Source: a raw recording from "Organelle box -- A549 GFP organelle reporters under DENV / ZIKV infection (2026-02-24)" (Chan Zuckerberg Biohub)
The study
Live human lung adenocarcinoma A549 cells, each well carrying one GFP-tagged organelle marker, are imaged in 3D every 6 h on a spinning-disk confocal, in two uninfected wells, one with dengue virus and one with Zika virus. The collection allows organelle appearance to be compared across these conditions.

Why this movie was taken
It is one of 9 fields from the dengue well C3 with this marker; companion movies show other fields of this well, uninfected wells A3 and B3, and Zika well D3. Left panel: GFP-tagged VPS35, a marker for retromer / endosomes, as a maximum projection that may not span the whole cell depth, shown with gamma 0.7 and fixed contrast; the brightest parts can saturate. Right panel: label-free phase of the same field, one plane. Scale 0.352 µm per pixel. Four frames, at 0, 6, 12 and 18 h after the first; filming began a few hours after virus was added, dose not given. No channel reports which cells are infected. Cells can move, divide or detach unseen between frames. Bleaching, drift and focus are not corrected. Fields of one well may overlap and are not independent replicates.

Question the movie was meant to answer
What, if anything, happens to the VPS35 signal and to the cells over 18 h in a dengue-exposed well, and does it differ from uninfected wells?

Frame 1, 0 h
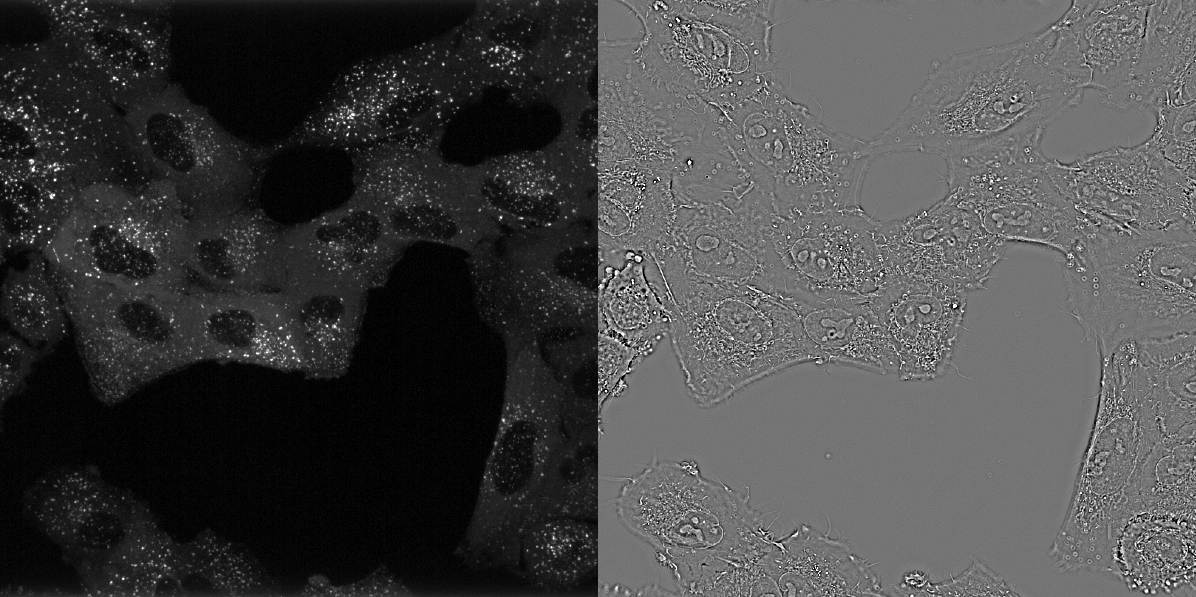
These A549 cells sort endosomal cargo with retromer, a complex whose core subunit, VPS35, carries the GFP here. In other cells, VPS35, VPS26 and VPS29 are recruited from the cytosol to endosomes by Rab7 and SNX3, where they help send receptors and transporters back to the Golgi or plasma membrane rather than on to lysosomes. Both pools are visible: a diffuse cytosolic haze, weak in the nuclei, and many small puncta, probably retromer-coated endosomes. In many cells the puncta crowd beside one side of the nucleus, as expected if dynein gathers endosomes near the microtubule-organising centre, while others scatter to the periphery. Puncta number and brightness vary between neighbours even now.

Dengue enters through endosomes, then replicates on remodelled ER, so the experiment asks whether retromer's distribution shifts as infection proceeds. Entry of the first virus may be largely over by this frame, and nothing identifies infected cells.

Most cells look healthy: they are flat, joined in an incomplete sheet around open gaps, with clear nucleoli in phase. A few more compact, coarsely granular cells, at the left and lower right margins, could be stressed, less spread or simply thicker. With no earlier frame, none of this can be assigned to virus.

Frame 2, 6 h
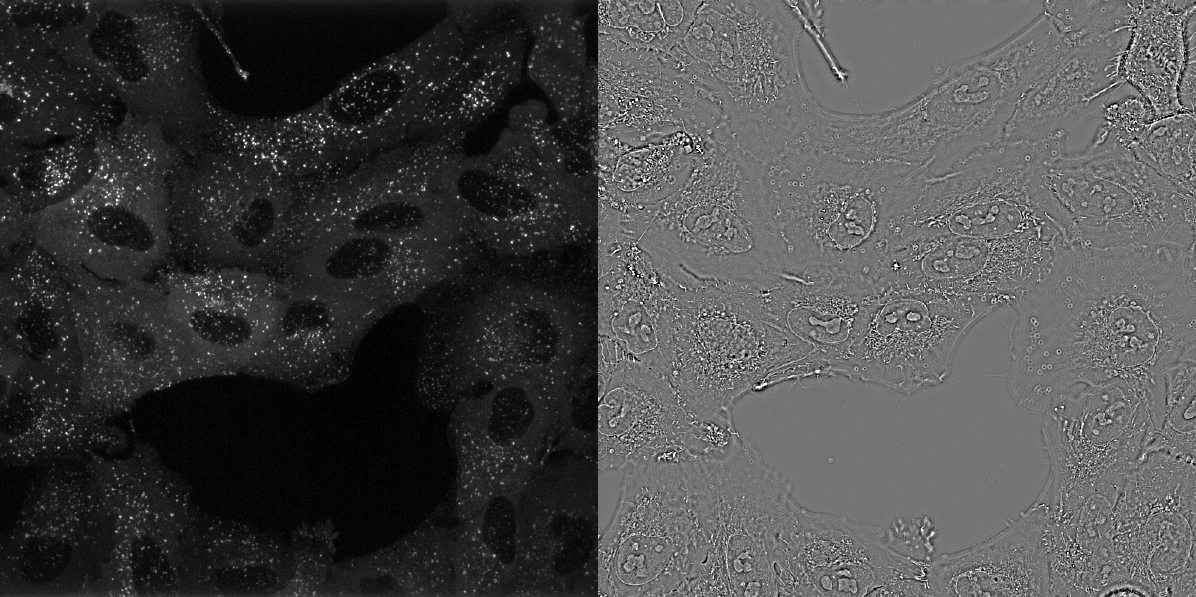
The A549 sheet is spreading into open space. Cells have covered one of the two small gaps, narrowed the other to a slit and roughly halved the large one, so open area falls from about 35% to 16% of the field. Migration and spreading, probably driven by actin-based protrusion at free edges, could explain this without any virus effect.

VPS35 remains on many separate puncta over a cytosolic haze, so retromer shows no obvious wholesale loss from endosomes. Its placement changes cell by cell. In the middle cell of the row above the large gap, probably the same cell in both frames, puncta that lay beside the nucleus near the free edge now lie on its opposite side. The microtubule-organising centre may have moved, or the whole cell turned.

Flat cells now occupy the left and lower right margins where compact ones sat, which weakens a stress reading, though replacement is possible. A compact cell with spiky edge fibres, at upper right, is probably in mitosis: short curved bars like condensed chromosomes lie inside it beside a clear zone, and VPS35 outlines no nucleus there. In other cells, disassembly of focal adhesions at mitotic entry pulls the margin back and leaves such retraction fibres [PMC9106588]. No clear infection-specific change appears.

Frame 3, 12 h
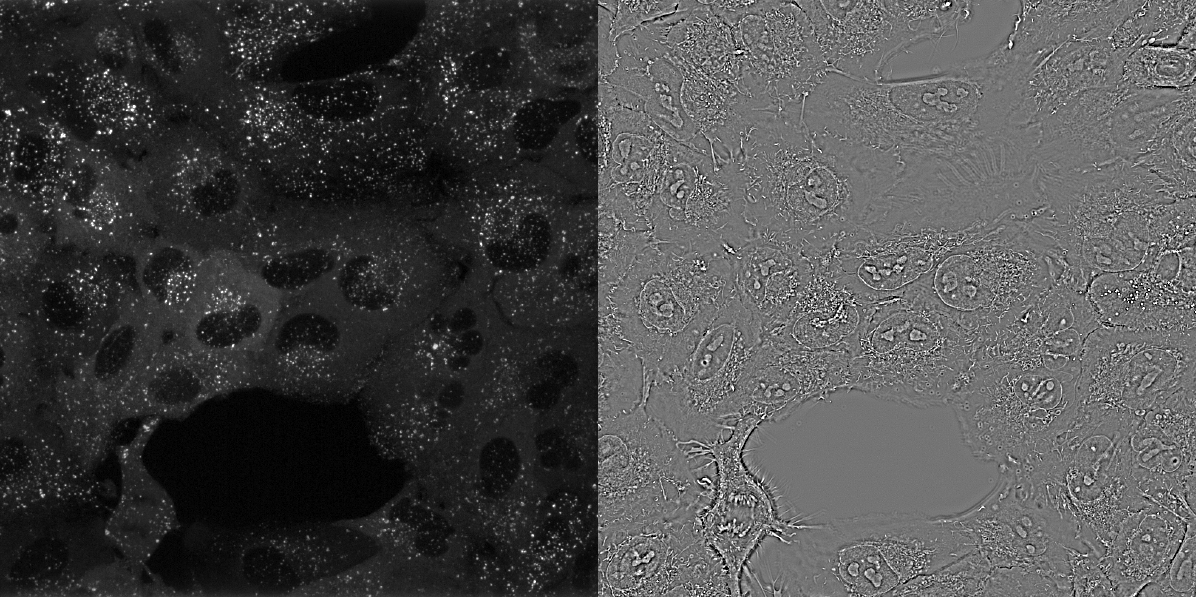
A cell at the large gap's left edge is dividing. In phase, two parallel rows of condensed chromosomes stand about 10 µm apart across a clear zone, as in anaphase, while retraction fibres still tie the drawn-in margin to the substrate. VPS35 outlines no nucleus in this cell; its haze fills the cell body, and its puncta lie scattered, with a few clumps toward the narrow end, instead of in one juxtanuclear group. Retromer therefore stays on endosomes through nuclear breakdown. Division, with migration, helps explain why more nuclei crowd the field as open area falls to about 8%.

Among interphase cells, retromer placement still varies. In the cell with the brightest cytosolic haze, VPS35 puncta spread broadly on one side of the nucleus at 6 h and now form a compact cap against it, perhaps through dynein transport or crowding that reshapes the cell. Neighbours hold puncta in nuclear hollows or over the nucleus in projection. Across the field, however, puncta are no more clustered than before, so this is not a general collapse toward nuclei, and it gives no support to a dengue effect.

Some cells on the right now have lobed or multipart nuclei. In phase, several lobes have their own envelope outline and some contain nucleoli, so at least these are real nuclear shapes rather than vacuoles. Faulty mitosis or deformation by crowding could produce them; dengue cannot be assigned.

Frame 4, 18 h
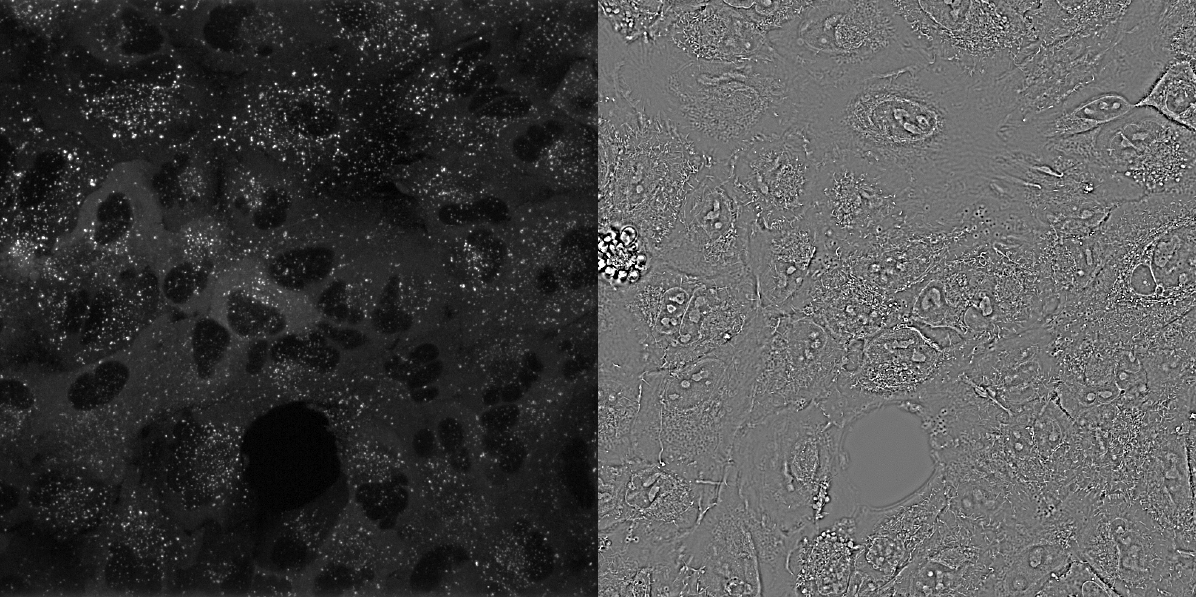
The A549 sheet has nearly sealed itself. Cells have covered the upper gap and advanced around the large one, leaving a small rounded hole, about 2% of the field. A broad, flat cell now occupies its left side, where the anaphase cell stood, and a compact, coarsely granular cell with small edge blebs lies just below. Either could be a daughter respreading after division, but six hours unseen leaves their descent unknown.

Retromer remains on discrete endosomes. In the cell with the brightest cytosolic haze, the compact VPS35 cap has loosened into a band along the same side of the nucleus, so the gathering at 12 h was probably fluctuating transport or cell reshaping rather than progressive collapse. The density of very bright puncta, about 8 per 1,000 µm² of cells, is below that at 12 h but the same as at 6 h, so it fluctuates without a lasting loss of retromer-coated endosomes.

At the left margin, a cluster of rounded blebs has appeared, probably a cell dying by apoptosis. Lobed or multipart nuclei persist on the right and now appear near the centre too, where cells are packed together; crowding, faulty mitosis or infection could contribute. One dying cell is not evidence of dengue, and nothing here shows which cells are infected.

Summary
These A549 cells sort endosomal cargo with retromer; in other cells, Rab7 and SNX3 recruit its VPS35 core to endosomes [PMC6031384], from which receptors return to the Golgi or plasma membrane. At 0 h VPS35 occupies many puncta over a cytosolic haze, crowded beside the nucleus in some cells and scattered in others, within a sheet broken by gaps. The cells then close the sheet: open area falls from about 35% to 16%, 8% and 2% of the field at 6, 12 and 18 h, through spreading, migration and division. A spiky cell at 6 h is probably mitotic, and one at 12 h is in anaphase, with retromer still on puncta. Also at 12 h, puncta form a cap against the nucleus in the cell with the brightest haze; by 18 h, if it is the same cell, the cap has loosened into a band, while puncta across the field become no more clustered. Lobed nuclei are plain at 12 and 18 h, and at 18 h one cell at the left margin has broken into blebs, probably by apoptosis. Retromer stays punctate throughout.

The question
VPS35 shows no lasting change in this dengue-exposed field. Very bright puncta number about 9, 8, 9 and 8 per 1,000 µm² of cells at the four times, and the haze level is nearly steady. Three uninfected fields, from two wells, also keep punctate retromer at overlapping densities (about 8 to 14), close their gaps, contain mitotic cells and, in one field, rounded granular bodies that are probably dying cells. Dengue therefore causes no detectable wholesale release or collapse of retromer here, and spreading or division cannot be credited to it. The one possible difference is nuclear: lobed or multipart nuclei were commoner in the dengue well at 18 h, but they occur in uninfected wells too. With one dengue well, unmarked infection, unknown dose and six-hour gaps, a small or cell-specific effect could be missed.

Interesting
1. Lobed or multipart nuclei increase as the sheet fills. In a small sample at 18 h, scored without knowing the source, 19 of 35 nuclei were lobed in three dengue fields and 10 of 34 in three uninfected fields. Crowding, faulty mitosis, fusion or infection could contribute; fields are not independent and the scoring was by eye. Confidence is high that the shapes are present, low that dengue raises their frequency. DNA, lamin and viral antigen staining with blinded counts across more wells would test this.

2. The dividing cell at 12 h keeps VPS35 on scattered puncta with no main juxtanuclear group, probably because microtubules have been rebuilt into a spindle. Rounded mitotic cells in uninfected wells also have scattered puncta. Confidence is high for anaphase, moderate for the dispersal. Imaging every few minutes through division with a microtubule marker would show when puncta scatter and regather.

3. Cytosolic haze differs between neighbours, and the brightest-haze central cell still carries many puncta, gathered in a cap at 12 h and a band at 18 h. It may express more GFP-VPS35 than its endosomes can bind, or simply be thicker. Confidence is moderate for the difference, low for the reason. Volume-corrected 3D ratios and photobleaching recovery, with viral antigen staining, would help.

